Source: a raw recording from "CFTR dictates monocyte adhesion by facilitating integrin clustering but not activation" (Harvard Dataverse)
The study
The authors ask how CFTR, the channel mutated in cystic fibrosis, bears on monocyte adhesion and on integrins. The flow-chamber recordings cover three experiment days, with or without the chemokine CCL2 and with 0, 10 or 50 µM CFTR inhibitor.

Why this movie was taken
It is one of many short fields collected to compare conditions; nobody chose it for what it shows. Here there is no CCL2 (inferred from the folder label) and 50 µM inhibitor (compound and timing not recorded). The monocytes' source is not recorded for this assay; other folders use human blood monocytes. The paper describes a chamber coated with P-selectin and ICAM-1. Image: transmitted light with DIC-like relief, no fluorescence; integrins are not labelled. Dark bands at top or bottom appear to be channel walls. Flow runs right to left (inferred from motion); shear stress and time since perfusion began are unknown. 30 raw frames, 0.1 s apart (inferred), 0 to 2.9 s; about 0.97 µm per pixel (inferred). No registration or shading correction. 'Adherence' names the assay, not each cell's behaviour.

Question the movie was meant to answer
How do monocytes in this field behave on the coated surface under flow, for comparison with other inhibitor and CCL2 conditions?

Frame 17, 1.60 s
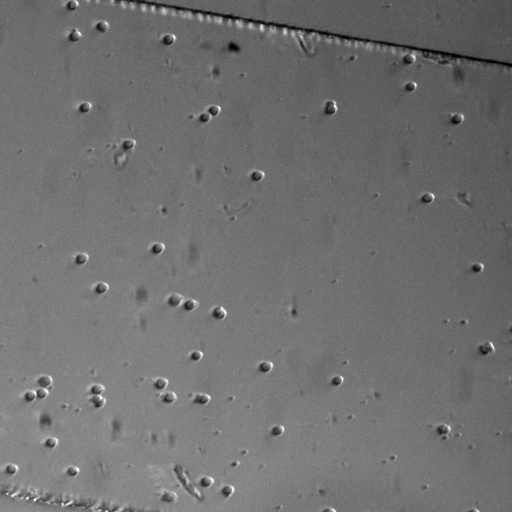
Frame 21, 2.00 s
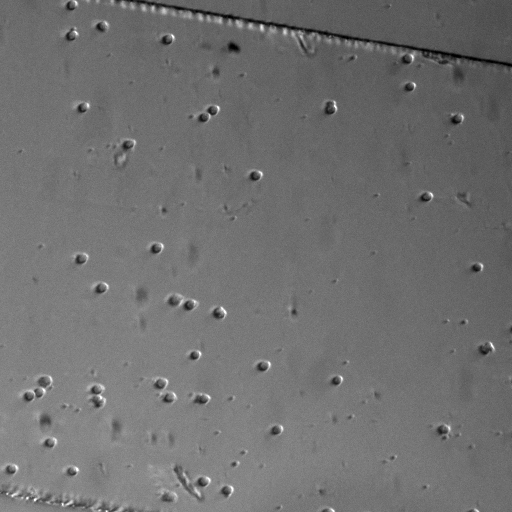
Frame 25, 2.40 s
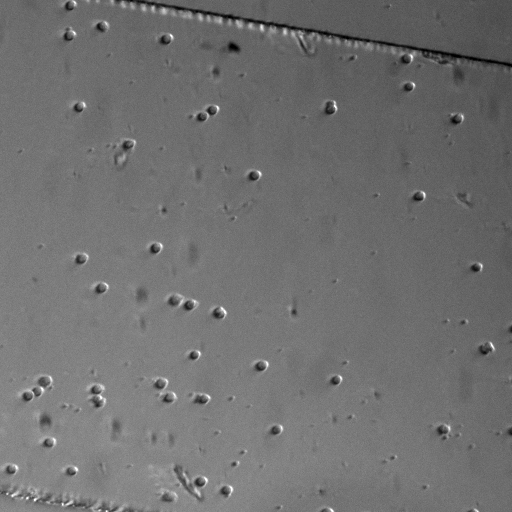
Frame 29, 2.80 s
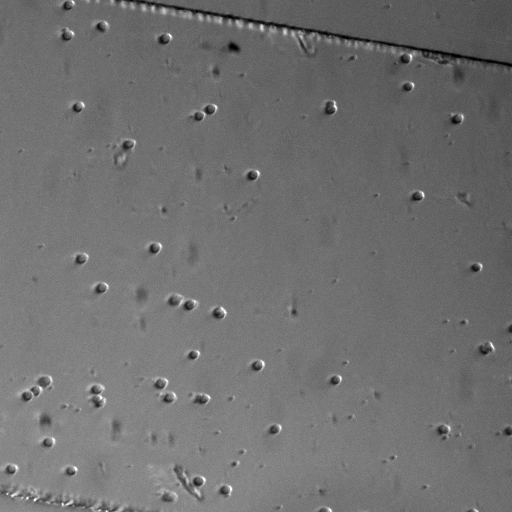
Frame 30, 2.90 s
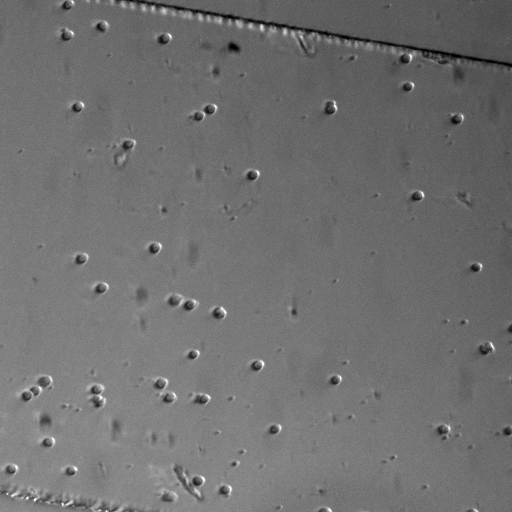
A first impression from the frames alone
A fast roller swings sideways, then almost stops for the last 1.3 s: a candidate roll-to-hold transition. By eye on the close-ups, this monocyte covers a little over one cell diameter by 1.6 s. It then moves only about a tenth of a diameter through 2.9 s, roughly a tenfold drop in pace. The change follows a cross-channel swing at about 1.3-1.6 s that is steeper than the wall tilt. The notes called an earlier part of this stall too short to be arrest and the summary reported no lasting conversion, but the stall lasts to the end of the movie. A cell pivoting onto a new off-centre anchor and then holding would fit (inference). PSGL-1 signalling can extend beta2 integrins without chemokine in neutrophils (established there), so slowing without added CCL2 is plausible, but more selectin bonds, a sticky spot or a long pause could do the same.

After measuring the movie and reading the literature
A rolling monocyte slows sharply but keeps creeping
One white blood cell rolling along a sticky surface swung sideways and then slowed about sevenfold without stopping; 20 other rolling cells of 139 in six recordings were at least as slow at the end, but the clips are too short to show whether this cell would have rolled on.

Two tests that the question needs could not be run. The movie ends during the slow spell, so whether this cell rolls on is unknown, and nothing in it labels integrins. A third test came out against my first reading: of 10 sharp fast-to-slow falls among 139 usable rollers in six movies, 5 could be followed for 0.5-1.0 s, and only 1 doubled its speed; none reached 4 px/s. I therefore do not claim that such falls usually end.

What the first reader saw is real. The cell rolls 15.2 px in 1.6 s, swings across the channel at about 34 degrees in frames 13-17 (rollers in the field average 9 degrees), then covers 1.8 px in 1.3 s. The drop is 7.2-fold, the largest of 139, and exceeds what shuffling its own steps gives (p = 0.009 in blocks, uncorrected for selection). These are raw frames with no projection, averaging or registration, and neither drift nor repeated frames explain it. Excerpting matters, though: "lasts to the end" is set by where a 3 s file stops, and the cell was picked for its sharp change.

"Almost stops" needs qualifying. Held objects moved at a median 0.02 and at most 0.19 px/s over the last 1.3 s; this cell moved at 1.36. It is slow rolling, not arrest.

Its slow speed is also common. 3 of 21 rollers here and 21 of 139 overall, this cell included, were that slow over the last 1.3 s; 37 of 139 had some such stretch. Of 30 with follow-up, 9 reached twice this cell's late speed and 6 reached 4 px/s; 21 reached neither. One neighbour crept for 1.6 s, then slipped about 6 px in 0.2 s. Other rollers in the field fell only from 3.83 to 3.55 px/s on average, with a median per-cell ratio of 0.80, so a flow change is at most a small part.

The likeliest account, at about 75%, is stop-and-go selectin rolling. A pivot onto an off-axis tether, a stickier part of the cell or local integrin bonds are untested causes. The nearest paper I opened, PMC10164934, shows stop phases on P-selectin, lengthened by ICAM-1, in neutrophils and HL60 cells. What remains new is one monocyte's swing before slowing. Both of 2 fast swinging cells then halved their speed, but so did 14 of 32 fast cells without a swing. That is too few to mean anything.

The study's paper could not be opened. The observation stands; the roll-to-hold reading is not supported, though not excluded.

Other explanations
1. True roll-to-hold conversion by beta2 integrin on ICAM-1: about 10-15% for a coming hold; the integrin part cannot be tested in unlabelled images. For: ICAM-1 is described as coated; neutrophils on P-selectin show sub-second local integrin activation; 4 of 5 followed sharp falls stayed slow. Against: the cell still creeps 7 times faster than the most mobile held object, and 20 other rollers of 139 end at least as slow.
2. Local integrin bonds lengthening a pause without arrest: compatible, and not separable from selectin bonds (a subset of the best explanation).
3. Patchy adhesiveness of the cell surface: possible. Rolling HL-60 cells show average dwell times varying over tenfold around the circumference. Rotation was not tracked here.
4. Sticky surface patch: possible. Whether another cell crossed the spot was not tested.
5. Flow drop: cannot be the main cause. The 20 other rollers averaged 3.83 px/s before (frames 9-17) and 3.55 px/s after, though the typical cell did slow by about a fifth (median ratio 0.80). Flow itself was not measured.
6. Tracking or drift artefact: excluded.

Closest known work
Nearest: PMC10164934 (opened), frame-by-frame rolling of neutrophils and HL60 cells on P-selectin with or without ICAM-1. Stop phases are a normal part of rolling, and ICAM-1 lengthens them and lowers speed; the passages read mention no added chemokine. Same: stop-and-go on the same ligand pair. Differs: other cell types, and statistics rather than one swing-and-slow event. Left as new: only this one monocyte's swing before slowing, which is not shown to matter.
PMC5349612 (opened): uneven adhesion around rolling HL-60 cells, with dwell time varying over an order of magnitude. Same: large speed swings in one cell. Differs: rotation tracked, no ICAM-1 mentioned in the passages read.
PMC4928115 (opened): tether breakage gives forward microjumps of neutrophils on P-selectin. Related load transfer; differs in shear, cell type and membrane label.
PMC9692129 (opened): P-selectin causes local beta2 activation in sub-seconds and global activation over minutes in neutrophils. It supports plausibility only.

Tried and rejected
The first crop missed the cell because the panel title offset was not removed; corrected in a check. One tracking script returned nothing and was rewritten. An apparent 41-fold stall in CFTR 50 uM field 4 was a tracker hop of about 8 px onto a neighbouring cell and was dropped. Field-wide flow change and drift were tested and rejected as the main cause. The first version's creep of '25 times held cells' was replaced by the measured held-object range. Its 85% was lowered because sharp falls resumed in only 1 of 5 followed cases. Rotation and repeat passages over the same spot were not tested.

